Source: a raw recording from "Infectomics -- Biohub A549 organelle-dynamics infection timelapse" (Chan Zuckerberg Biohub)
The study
Live A549 human lung adenocarcinoma cells carrying fluorescent reporters are imaged over time on Mantis, a combined label-free and light-sheet microscope, either uninfected or exposed to Zika or dengue virus. With this marker pair the record lists nine uninfected fields (well B1) and nine dengue fields (well B2). Fields of one well can overlap, so they are not independent replicates.

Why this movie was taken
It is one field of the dengue condition (multiplicity of infection 5), to compare with uninfected fields shown at the same fixed contrast. It was not chosen for its content and may be uneventful. Top panel: fluorescence, green = H2B (nucleus), magenta = CAAX (plasma membrane). Bottom panel: label-free phase of the same field, one plane. No channel reports which cells are infected. 44 frames, 28.1 min apart, from 4 h to 24.13 h after infection (taking the archive's stated time as the first frame); 0.182 µm per pixel. Fluorescence is a projection that may not span the full cell depth, shown with gamma 0.7; the brightest parts can saturate. Bleaching, drift and focus are not corrected.

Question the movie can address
What, if anything, changes in the nuclei, plasma membranes and phase appearance of these cells over this period, and does it differ from uninfected fields?

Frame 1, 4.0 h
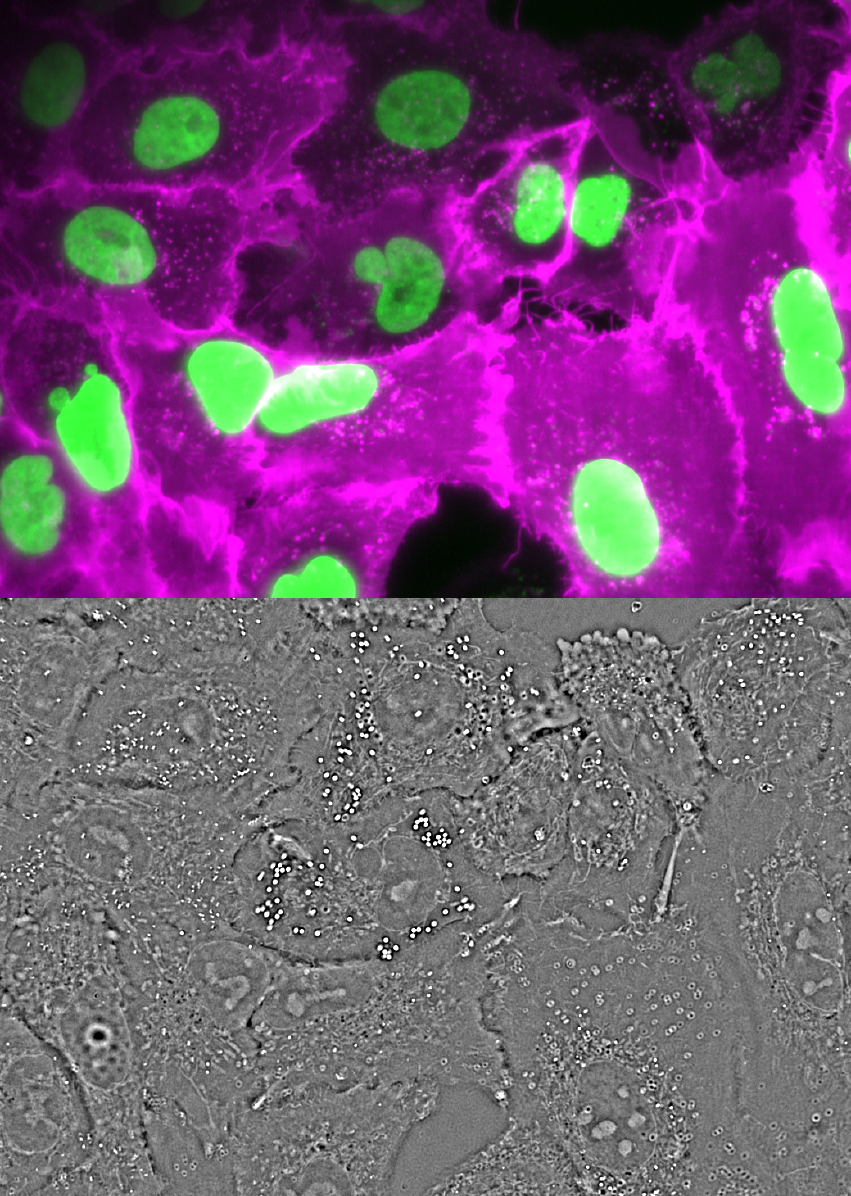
These A549 cells form a nearly closed epithelial sheet in which each cell must hold its contacts, traffic membrane and keep its genome intact while dengue virus may be starting to replicate. H2B sits in nucleosomes and so reports chromatin. The lipid-anchored CAAX reporter marks plasma membrane and some internal vesicles, seen here as puncta around several nuclei. In other work, dengue enters by endocytosis, then translates and copies its RNA on remodelled ER membranes, with new virus typically released from about 12 h or later. The movie asks whether that hidden program reaches nuclear shape, cell borders or organelles.

At 4 h the sheet looks alive and in interphase. Chromatin is decondensed, phase shows intact nucleoli, and neighbours meet at ruffled, overlapping borders, with fine protrusions or retraction fibres reaching into the few gaps. Two small, closely apposed nuclei separated by bright membrane are probably recent daughters. Refractile droplets, probably lipid, crowd some cells and not others. Several nuclei are lobed or carry small buds, which is common in this aneuploid cancer line and so cannot be credited to virus this early. Reporter level varies widely between cells, and the brightest nuclei saturate, hiding their chromatin texture. Nothing here identifies an infected cell.

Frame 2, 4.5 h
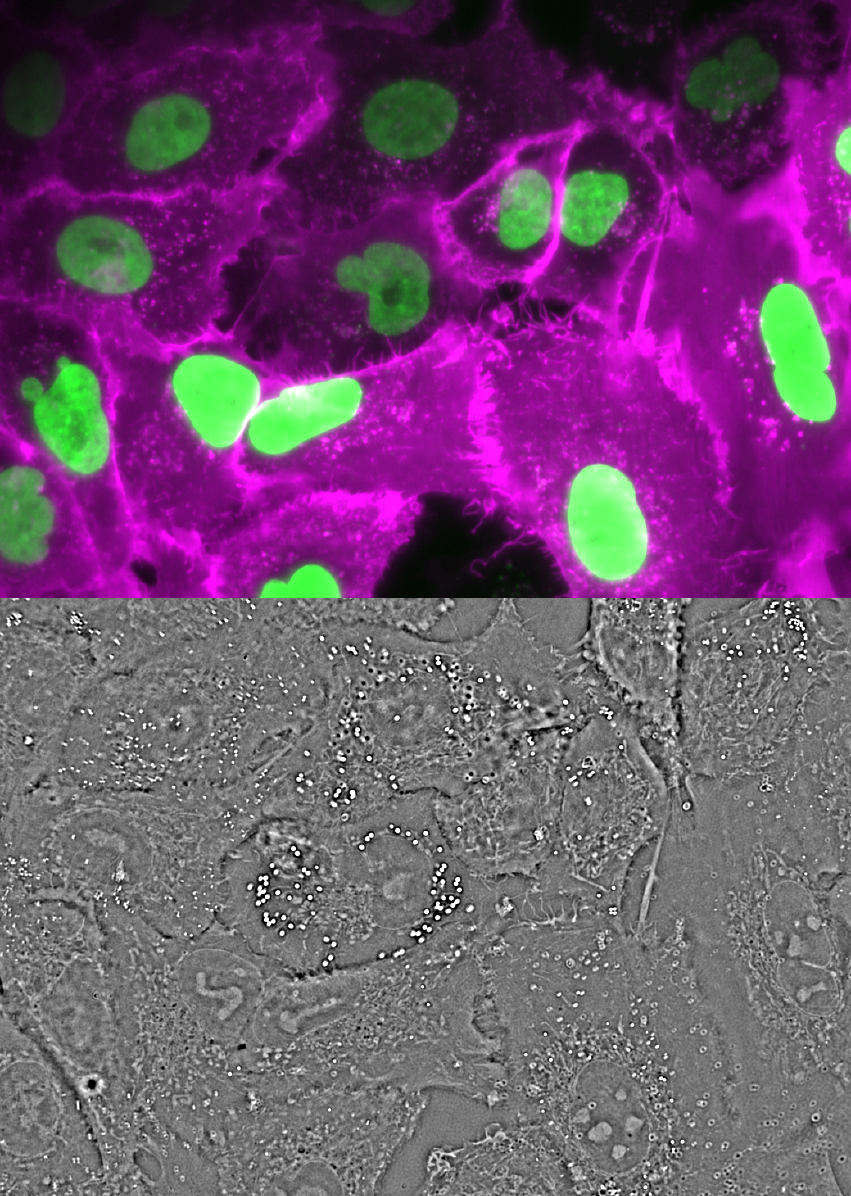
The sheet stays in interphase and spends this half hour on ordinary epithelial housekeeping: moving cells and renewing contacts. The clearest mover is the granular cell beside the paired nuclei, whose free edge carries a row of rounded blebs in phase. It has now narrowed and extended into the neighbouring gap, uncovering the pair, so CAAX outlines each of those two cells more fully. It carries little reporter, so phase tracks it better than fluorescence. Cortical contraction that pushes out blebs, together with actin-driven protrusion, probably powers this; the cell keeps its shape and contacts, so the blebs need not mean death. Elsewhere, fine CAAX-marked spikes reach from a bright cell over its neighbour, as contact-probing filopodia would.

In the cell with the lobed nucleus, refractile droplets that were clustered now sit more evenly around the nucleus. Droplets ride on microtubules, so this is probably transport rather than new lipid.

The budded nucleus keeps a small attached bud, while its larger one already looks like a separate round body. Its dimmer H2B reveals mottled chromatin, but several nuclei dimmed, so bleaching or focus may explain that. Nothing here is specific to dengue.

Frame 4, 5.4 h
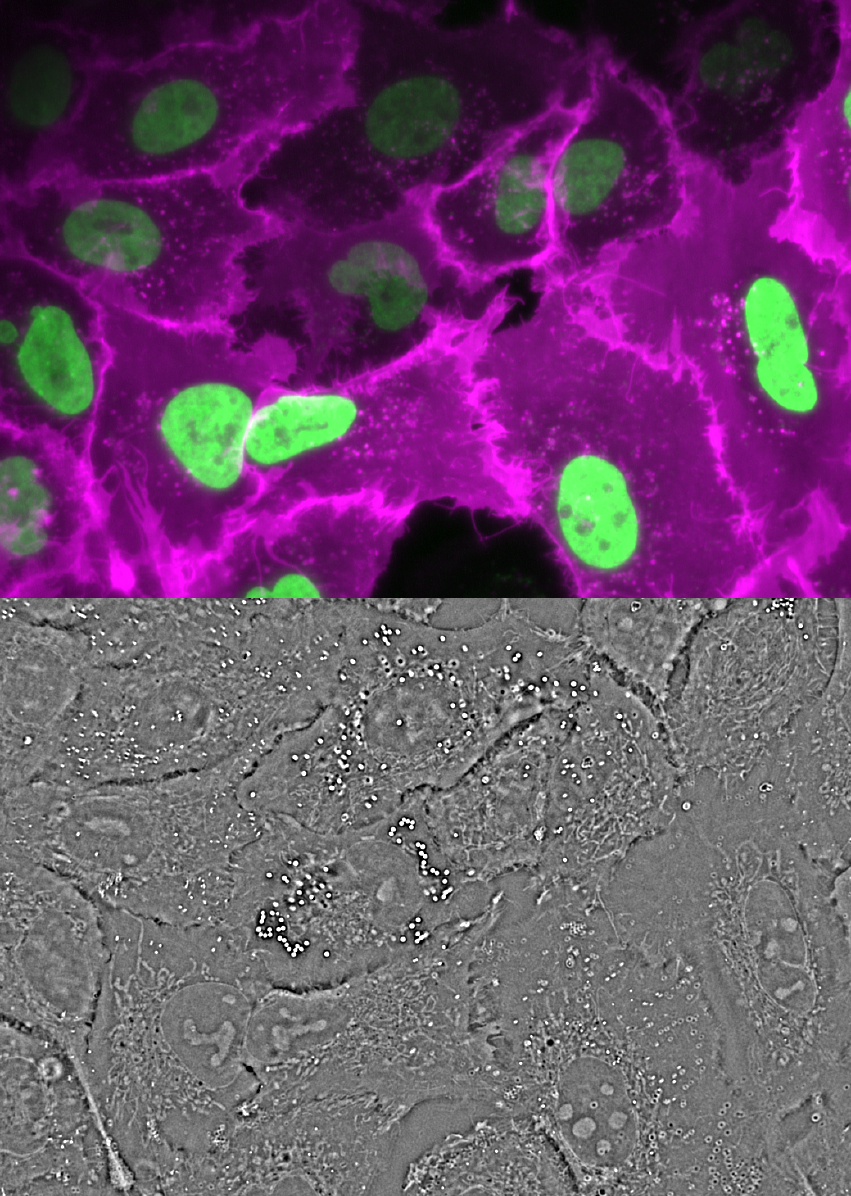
The sheet is closing its gaps as neighbouring cells spread into space that others give up. A straight, CAAX-marked strand ran down beside the paired cells, in line with the granular cell's tail. By 4.9 h its far end has let go, leaving a short thread along the pair's edge. A broad lamella from the bright cell with the constricted nucleus occupies that place and already meets the pair; the thread is no longer distinct by 5.4 h. Tail release followed by Rac- and Arp2/3-driven spreading would probably explain this. The granular cell still bleeds small blebs from both flanks at 4.9 h, but its margin is largely smooth by 5.4 h, so that blebbing was reversible. Below the pair, a filopodia-crossed gap has shrunk to a small opening.

The brightest nuclei now reveal H2B-poor holes, but these match nucleoli already visible in phase. Falling signal has unmasked them, so chromatin need not have reorganised. The detached round body beside the budded nucleus stays clear of a smoother main nucleus, so it may be a micronucleus, a common product of chromosome missegregation.

Droplets around the lobed nucleus have regrouped into clumps, supporting reversible transport. Nothing here points specifically to dengue.

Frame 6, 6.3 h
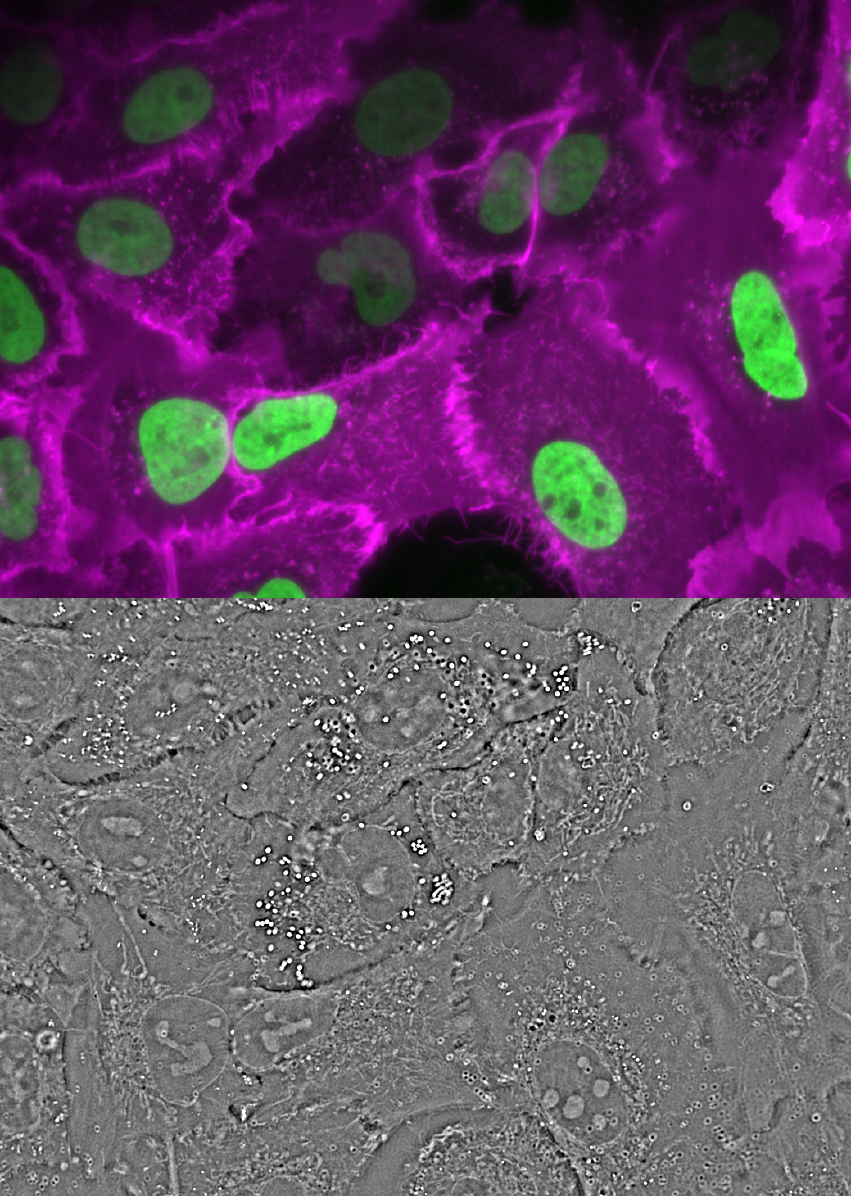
The sheet remains in interphase and keeps remodelling its contacts, with cells letting go in one place while holding their borders in another. A long phase-visible tail from the left-hand cells has gone by 5.9 h, while the neighbouring budded nucleus shifts several micrometres toward the field edge. Adhesion release and actomyosin contraction probably drew the tail in. That shift takes the suspected micronucleus out of view, so its fate cannot be tested. The gap below the paired cells has stopped closing and remains a small opening.

CAAX now shows short, fine projections across the well-spread cells, while perinuclear puncta fade in several of them. Microvilli or filopodia would look like this, but a shift in focus could swap vesicles for surface membrane without any change in trafficking.

The lobed nucleus now presents a rounder body with one prominent bud, perhaps by turning or being reshaped by cytoskeletal forces. Beside it, droplets pack into a tight cluster while others spread out, again favouring transport. Nucleoli stay intact, and nothing distinguishes infection from ordinary behaviour.

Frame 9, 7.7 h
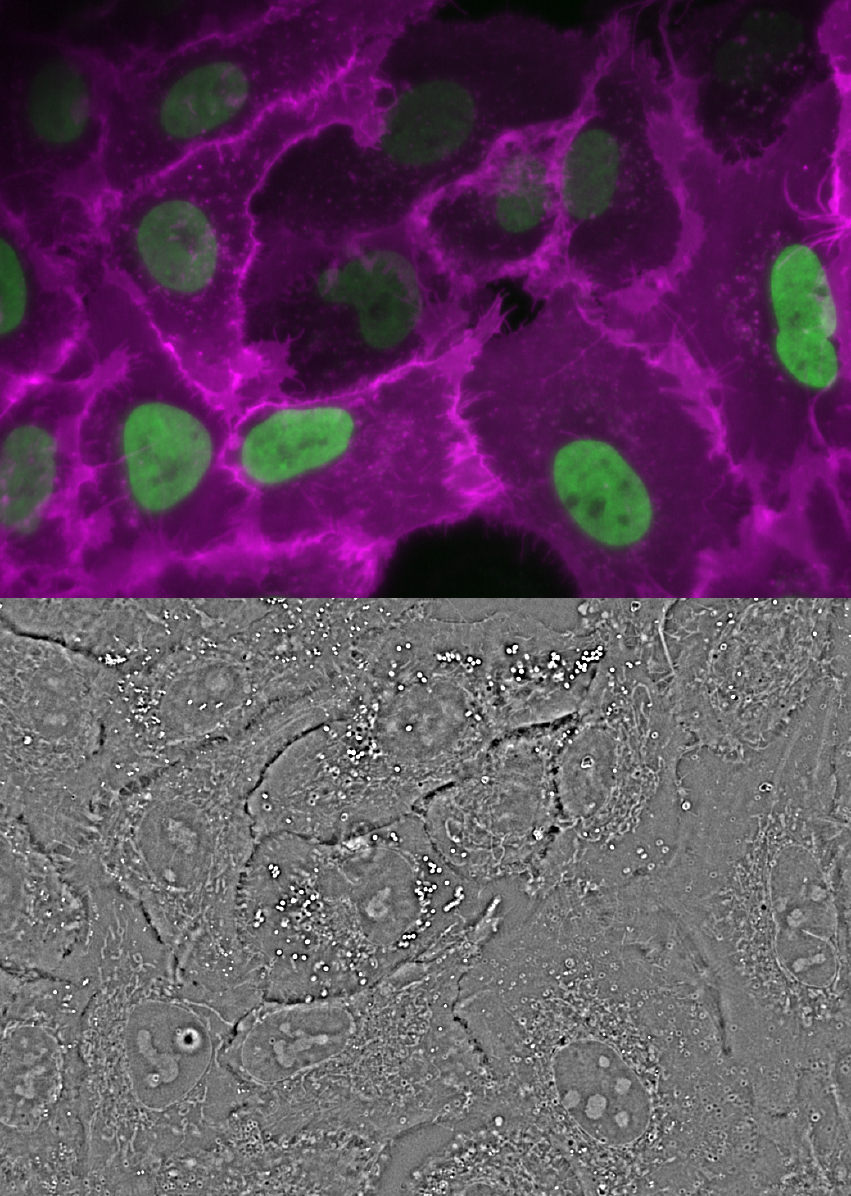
The sheet is redistributing cells: some neighbours pull apart while others tighten their borders. The two bright nuclei that sat against one shared membrane move 5–6 µm further apart, most of it by 6.8 h. At 7.3 h phase shows the elongated cell drawing in its rear edge. Its opposite end pushes a filopodia-bearing tip into the opening below the paired cells, so rear contraction and front actin assembly are probably coupled. Even so, the opening persists. Beside the constricted nucleus, a broad lamella narrows and leaves radiating strands, probably retraction fibres.

Phase rims sharpen around the droplet-rich cells, as thicker, more contracted edges would look. CAAX puncta gather over one paired nucleus and at the notch of the lobed one. Juxtanuclear Golgi or recycling endosomes would fit; CAAX does not report viral ER compartments.

The fine surface projections fade, keeping focus a plausible explanation. H2B dims sheet-wide with nucleoli intact, favouring bleaching over chromatin loss. Nothing marks infection.

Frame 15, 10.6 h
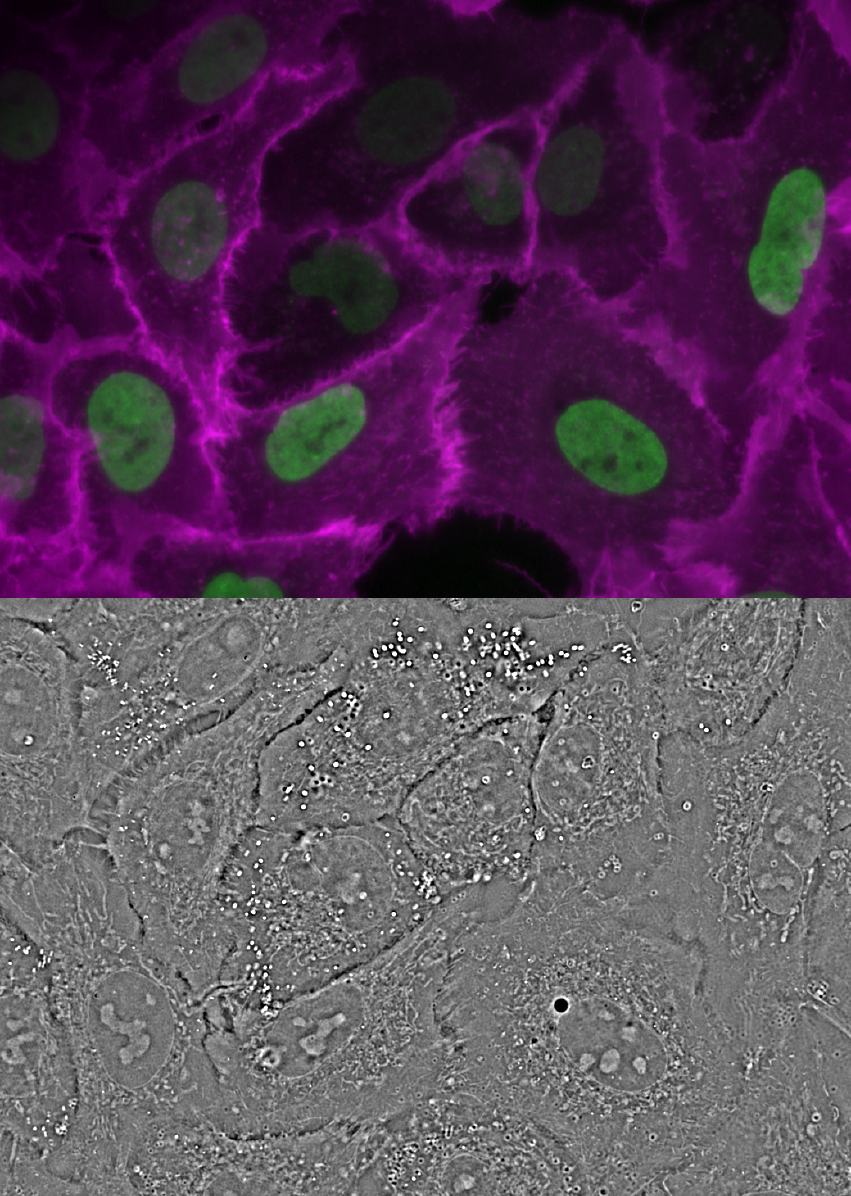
The sheet keeps shifting its cells without breaking up. The two bright nuclei that were parting move about 9 µm further apart, each carried with its cell. Above the left one, a small CAAX-free opening appears by 8.2 h, persists to 9.6 h, then nearly closes. At 10.6 h that cell's bright border abruptly lies close over its nucleus, with a dimmer area beyond, so it probably withdrew an overlapping lamella through adhesion release and actomyosin contraction.

The paired cells' broad, ruffled overlap narrows to a thin, straight CAAX line, as a contact under junctional tension would look. The elongated cell's filopodial tip flattens against the opening, which still persists.

Droplets in the lobed-nucleus cell leave their flanking clumps and spread toward its border, extending the transport seen earlier. The lobed nucleus keeps its connected bud, and the large nucleus turns roughly 20°, probably by cytoskeletal torque. No cell visibly divides or dies; ongoing viral replication would be silent here.

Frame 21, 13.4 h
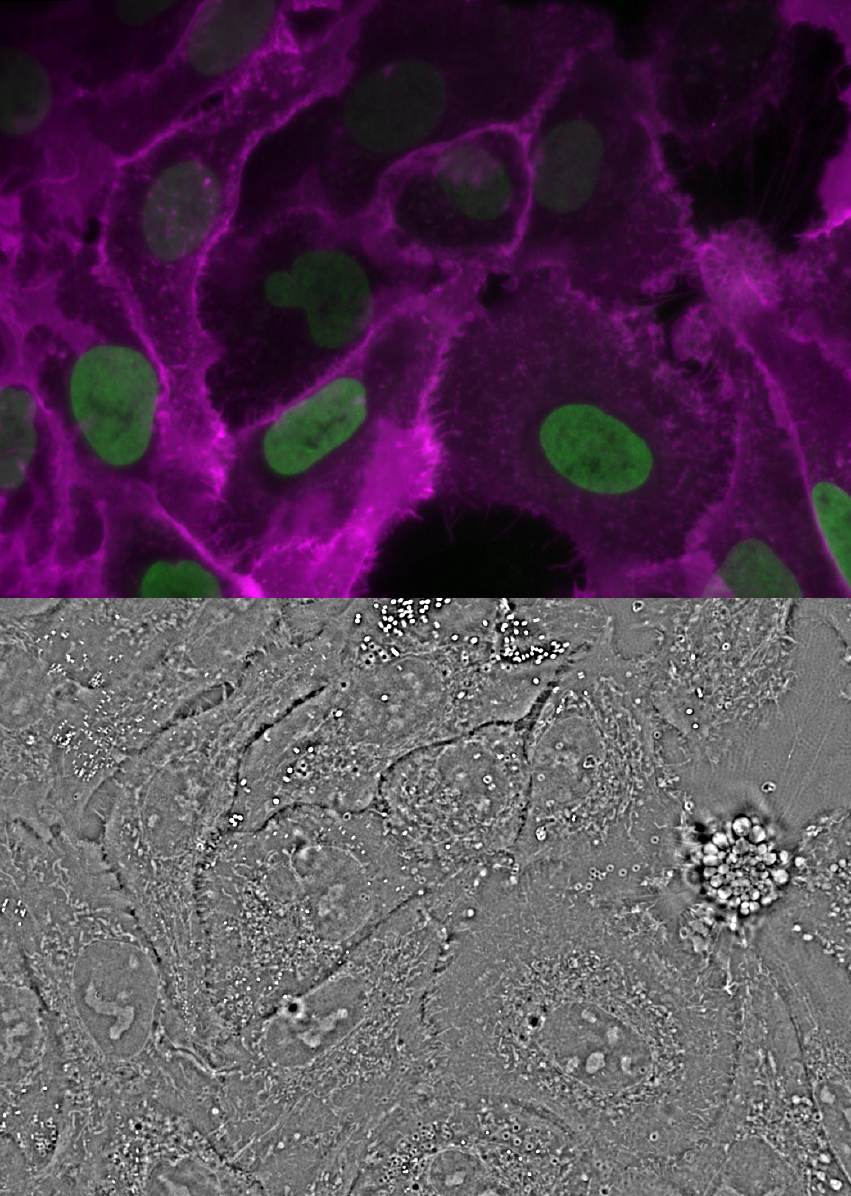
One cell abruptly collapses, probably by apoptosis. The bright constricted-nucleus cell was still flat at 12.9 h, with smooth H2B and no mitotic condensation. By 13.4 h it has contracted into a rosette of refractile blebs, with CAAX gathered in the mass. Thin retraction fibres cross the area it vacated. Caspase-activated ROCK driving actomyosin contraction would explain such blebbing within 28 min. Its interphase-looking nucleus no longer shows clearly, but the rounded cell may rise beyond the projection, so DNA loss or fragmentation cannot be judged. Dengue, light stress or background death could each be responsible; one death does not identify the cause.

Nearby cells stay flat with intact nucleoli. From 12.0 h, a CAAX-rich lamella spreads along the elongated-nucleus cell where it borders the large CAAX-dark area. Phase shows a nucleolated nucleus and organelles in that area, so it is largely a low-reporter cell and not open ground. The phase-dark body beside the large nucleus, probably a fluid-filled vacuole, shrinks sharply after 12.0 h. Droplets in the lobed-nucleus cell spread further and look finer, and fewer stand out.

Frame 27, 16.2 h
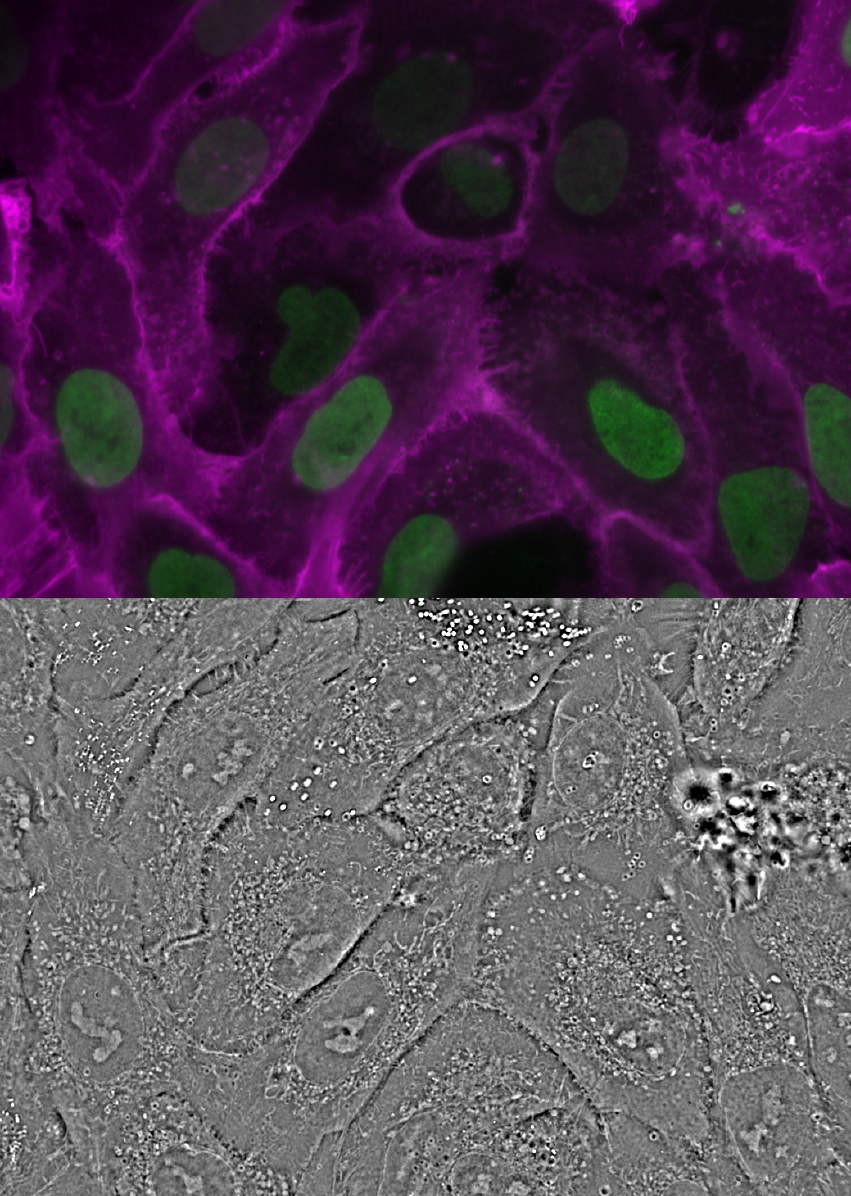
The dead cell now finishes the break-up that its blebbing began, and a second cell probably joins it. At 13.8 h a small, compact H2B body appears at the edge of the CAAX mass, and by 15.7 h this remnant carries more than one bright piece. Condensed, fragmenting chromatin strengthens the case for apoptosis, probably through caspases and their nucleases. At 14.8 h another refractile, blebbed mass with its own small H2B bodies stands beside it at the edge of the field, where a cell had shown a coarse, vesicular margin. That is probably a separate death, though most of the cell lies out of view.

From 14.3 h a CAAX-rich neighbour spreads into the vacated area. Some fragments come to overlie it, but attachment or engulfment cannot be told apart in a projection.

Below, a cell moves in from 14.8 h, bringing its nucleus into view by 15.2 h and forming a smooth, taut border against the large-nucleus cell. That cell's nucleus turns, narrows and becomes indented as borders close in, probably under crowding and cytoskeletal force, while droplets gather around it.

The other cells stay in interphase with intact nucleoli, and the cause of death remains unknown.

